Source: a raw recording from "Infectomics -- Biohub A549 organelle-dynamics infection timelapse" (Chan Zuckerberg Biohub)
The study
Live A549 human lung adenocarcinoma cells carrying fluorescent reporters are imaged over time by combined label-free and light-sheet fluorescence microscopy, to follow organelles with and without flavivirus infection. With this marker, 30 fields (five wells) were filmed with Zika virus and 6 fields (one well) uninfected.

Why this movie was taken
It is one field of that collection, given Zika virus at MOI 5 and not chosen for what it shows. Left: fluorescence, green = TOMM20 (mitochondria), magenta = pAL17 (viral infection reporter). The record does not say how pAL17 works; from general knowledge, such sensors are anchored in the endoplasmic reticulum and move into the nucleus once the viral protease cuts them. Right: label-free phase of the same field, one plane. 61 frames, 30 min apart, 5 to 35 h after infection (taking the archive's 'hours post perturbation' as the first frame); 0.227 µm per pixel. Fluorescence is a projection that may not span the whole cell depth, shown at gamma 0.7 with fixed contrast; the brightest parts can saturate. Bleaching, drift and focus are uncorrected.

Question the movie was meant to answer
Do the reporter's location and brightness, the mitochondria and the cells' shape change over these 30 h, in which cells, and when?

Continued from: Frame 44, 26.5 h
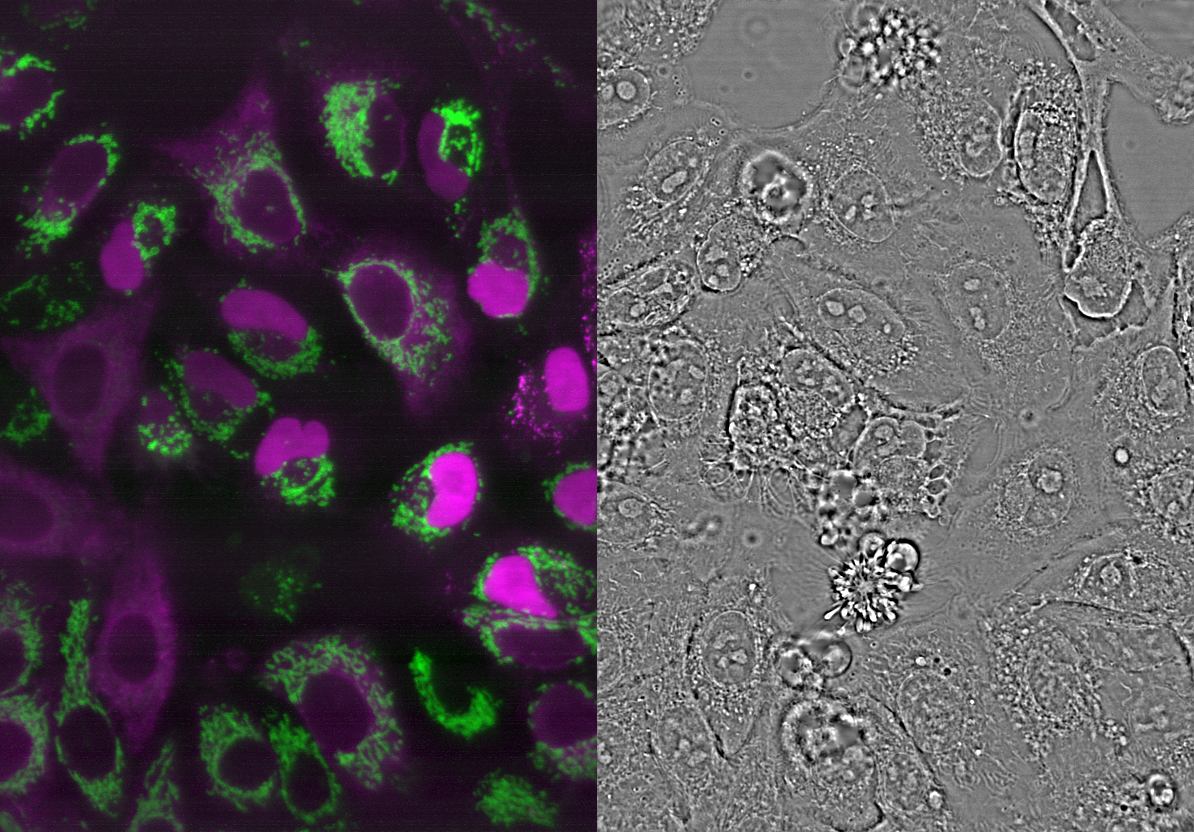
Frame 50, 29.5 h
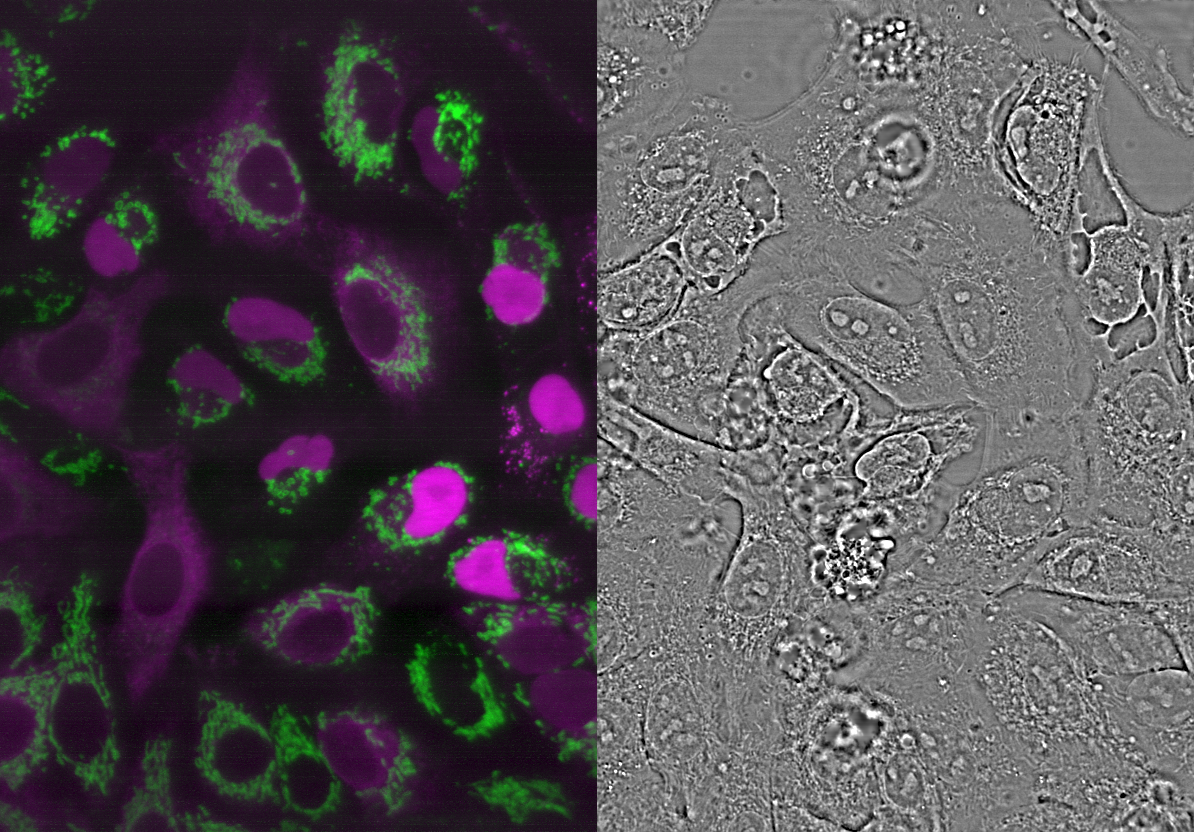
The field is splitting into cells that still grow and cells that are slowly contracting. A reporter-excluding cell in the lower centre, spread at 26.5 h, narrows by 27.0 h and is two compact daughters by 27.5 h. Both inherit TOMM20-labelled threads and re-form oval, pAL17-dim nuclei by about 28.0 h, so it shows no visible sign of infection, though that does not exclude it.

The left-side cell with hollow mitochondria finishes dying: TOMM20 falls from clumps to a trace by 27.5 h, and blebs remain in phase.

In strongly nuclear cells, short mitochondria rim pAL17-free zones that press nuclei into kidneys or wedges, and the moderately positive mid-left nucleus is now flattened the same way. In the mid-cluster cell phase shows the zone as a rounded, granular body fitted against the nucleus rather than an empty vacuole, which suits a membrane-packed viral ER compartment, still without a direct marker. That nucleus shrinks from about 113 to 85 square micrometres and loses nearly a third of its pAL17 while the brightest nuclei hold theirs, perhaps through leakage or falling synthesis. The candidate and the right-hand gap-edge cell also retract their margins, leaving lacy strands in the latter, probably a late cytopathic effect, but none of the three has blebbed.

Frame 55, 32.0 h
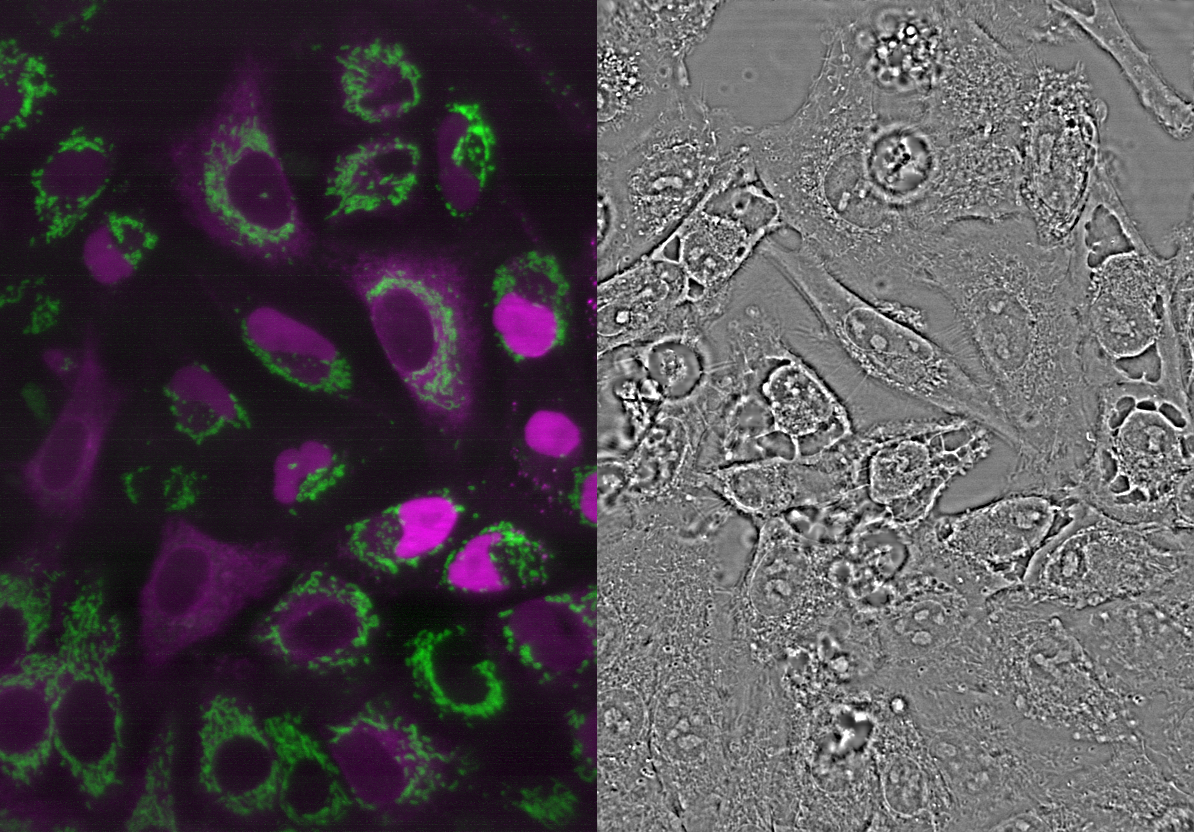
Division, death and slow contraction continue side by side. The upper cell with strong TOMM20 and little pAL17 is still flat at 31.0 h, rounds on retraction fibres by 31.5 h and is two respreading daughters by 32.0 h. Each inherits short mitochondria around a dim nucleus, so its mitosis is fast and shows no visible defect.

A reporter-excluding cell near the left margin is spread at 29.5 h but a bleb cluster with only scattered pAL17 remnants by 30.0 h, probably apoptotic. Another reporter-excluding cell moves in beside the remains by 32.0 h.

None of the strongly nuclear cells blebs, but retraction spreads among them. The right-hand cell with pAL17 puncta, flat at 29.5 h, hangs on lacy strands by 32.0 h; its puncta thin out and its nucleus shrinks, perhaps through vesicle loss or a change in cell height. The cell at the lower edge of the central gap also pulls in, its bright nucleus still indented by a mitochondria-rimmed zone, while the mid-cluster nucleus keeps losing pAL17. As cells contract, the gap widens and a moderately positive cell beside it narrows into a spindle. Cytopathic weakening of adhesion is possible, but contraction and motility could give the same picture.

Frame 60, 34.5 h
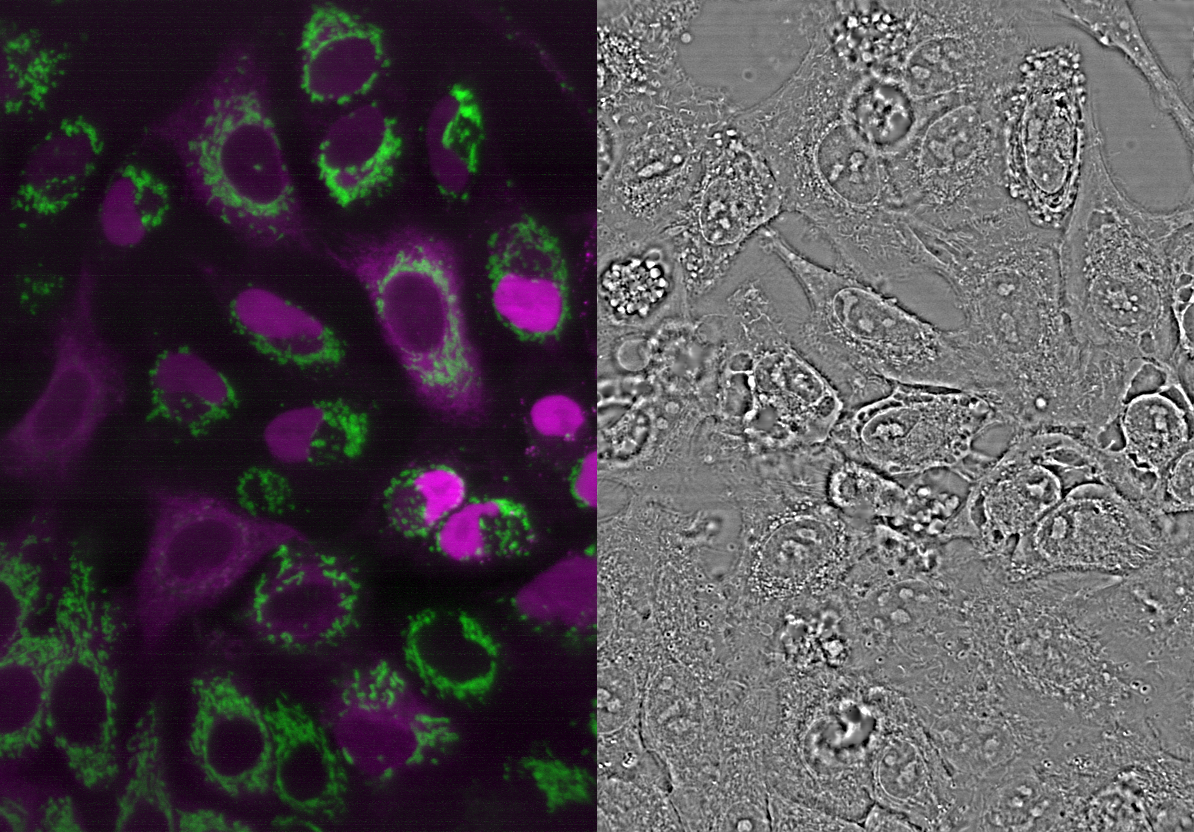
Retraction proves reversible in some nuclear-pAL17 cells, so it is not simply a step toward detachment. By 34.5 h the right-hand cell with the bright, indented nucleus and the upper-left cell with the wedge-shaped nucleus have lost their lacy strands and spread again. The mid-cluster cell also broadens, and its cleft nucleus smooths into an oval from 33.5 h and regains area while its mitochondrial cap loosens, so local tension probably helps shape the nucleus. Its nuclear pAL17 is now under half its 26.5 h level; neighbouring bright nuclei change far less, so bleaching alone does not account for it, and reduced reporter supply or leakage may.

The adjacent pair with the brightest nuclei instead compacts: the left nucleus becomes notched from 33.0 h, and short, punctate mitochondria surround both pAL17-free zones, consistent with the presumed viral compartments. The puncta-rich cell stays retracted, and the upper-right cell gains a beaded, granular margin as its pAL17 dims, perhaps before death.

At the left margin, a pAL17-poor cell is a bleb cluster by 34.0 h, probably apoptotic. The newest daughters spread fully around oval, pAL17-dim nuclei, so responses remain uneven.

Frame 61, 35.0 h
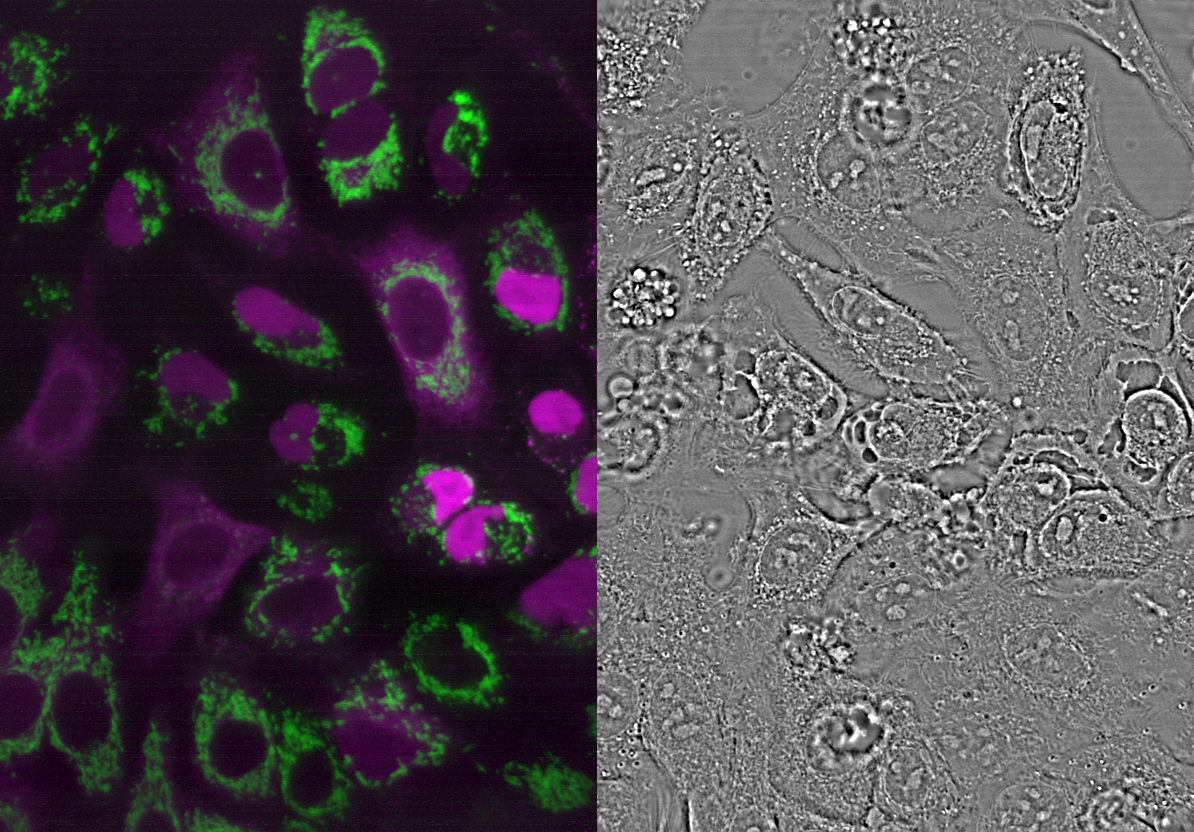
The infection response remains uneven to the end, and local remodelling still reverses within half an hour. In the mid-cluster cell, just left of the brightest pair, the nuclear edge that had smoothed becomes notched again and mitochondria separate around the pAL17-free zone beside it, while the TOMM20 ring lying over the nucleus, present since about 29 h, persists. Its nuclear pAL17 is now only moderate. Phase shows large holes opening along its retracting margin, so pressure from a presumed viral ER compartment and changing cell tension could both fold the nucleus. Its left neighbour and the puncta-rich cell also hang on lacy strands.

The brightest pair keeps indented nuclei and punctate mitochondria. The dim upper-right cell remains beaded but has not blebbed, so the suggested death is not seen.

Reporter-excluding cells stay spread with threadlike mitochondria. Over 30 h, strong nuclear pAL17, indented nuclei and mitochondria-rimmed zones go together in a subset. Nuclei in uninfected fields of this experiment only dim, which favours infection here, but deaths occurred with and without nuclear reporter and no viral marker identifies infected cells, so the cause of each death remains unproven.

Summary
Zika virus makes its proteins at the ER, and a cleaved reporter would be expected to enter the nucleus. At 5.0 h, A549 cells are spread, with threadlike mitochondria, pAL17 puncta and moderate pAL17 over many nuclei. Through 11.5 h they mainly migrate and divide; mitotic rounding, where it can be followed, ends in daughters, not death. One nucleus starts to fill with pAL17 between 8.5 and 9.5 h and has doubled by 11.0 h; its neighbour follows from about 11.5 h, and both reach roughly four times their dimmest level by 17-18.5 h, then plateau. Both daughters of a 6.0 h division later respond too, while other nuclei exclude the reporter throughout. From about 21 h, several positive nuclei are kidney-shaped or cleft beside mitochondria-rimmed zones, probably viral ER compartments. Cells die singly from 15.5 h, collapsing into blebs, usually within an hour; nuclear-reporter, excluding and pAL17-poor cells all die. From 26.5 h, strongly nuclear cells retract onto lacy strands, though some respread by 34.5 h. Excluding and pAL17-poor cells still divide at 27.5 and 32.0 h. Infection probably advances unevenly.

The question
The movie answers this largely for a subset of cells. Nuclear pAL17 rises from 9-12 h in mid-field cells and is brightest at 21-30 h, while other nuclei remain dimmer than their cytoplasm. In uninfected fields of the same experiment, nuclei begin equally bright but only dim, and none gains a late bright signal, so the rise goes with the virus, whereas early nuclear signal does not. One control well limits this. Mitochondria in strongly nuclear cells become shorter, ring-like or gathered around a clear zone, plainly by 26.5 h; ring-shaped mitochondria also occur without strong nuclear signal. Shape changes include indented nuclei from about 21 h, reversible retraction from 26.5 h and blebbing from 15.5 h. In sampled control frames, bleb clusters do not build up. Cell height, focus, variable expression and the lack of a viral marker leave single cells' infection unproven.

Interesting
First, short mitochondria enclose pAL17-free zones that press into positive nuclei (26.5 and 35.0 h), and phase shows such a zone as a granular body. A viral ER compartment is probable; in HeLa cells these grow from about 16 h (PMC10754076). But the mid-cluster nucleus smooths at 33.5 h and is notched again at 35.0 h, so tension contributes. Staining for dsRNA, NS3 and ER, with electron microscopy and a contractility inhibitor, would separate these causes.

Second, the mid-cluster nucleus loses about 60% of its pAL17 between 26.5 and 35.0 h while the brightest neighbour stays near its level. Nuclear leakage, reporter turnover or shut-off of host translation are possible. I am sure of the loss, not its cause. A free nuclear fluorescent protein and a reporter-synthesis block would test it. The early loss of pAL17 puncta, by contrast, is just as strong in uninfected fields, so it needs no viral cause.

Third, pAL17-poor and reporter-excluding cells die, yet similar cells divide late. Deaths could reflect unreported infection, bystander signalling or light stress, the last being less likely since uninfected fields filmed the same way show no comparable build-up of corpses. Viral antigen staining after filming, caspase reporters, interferon-pathway blockade and unilluminated controls would discriminate.

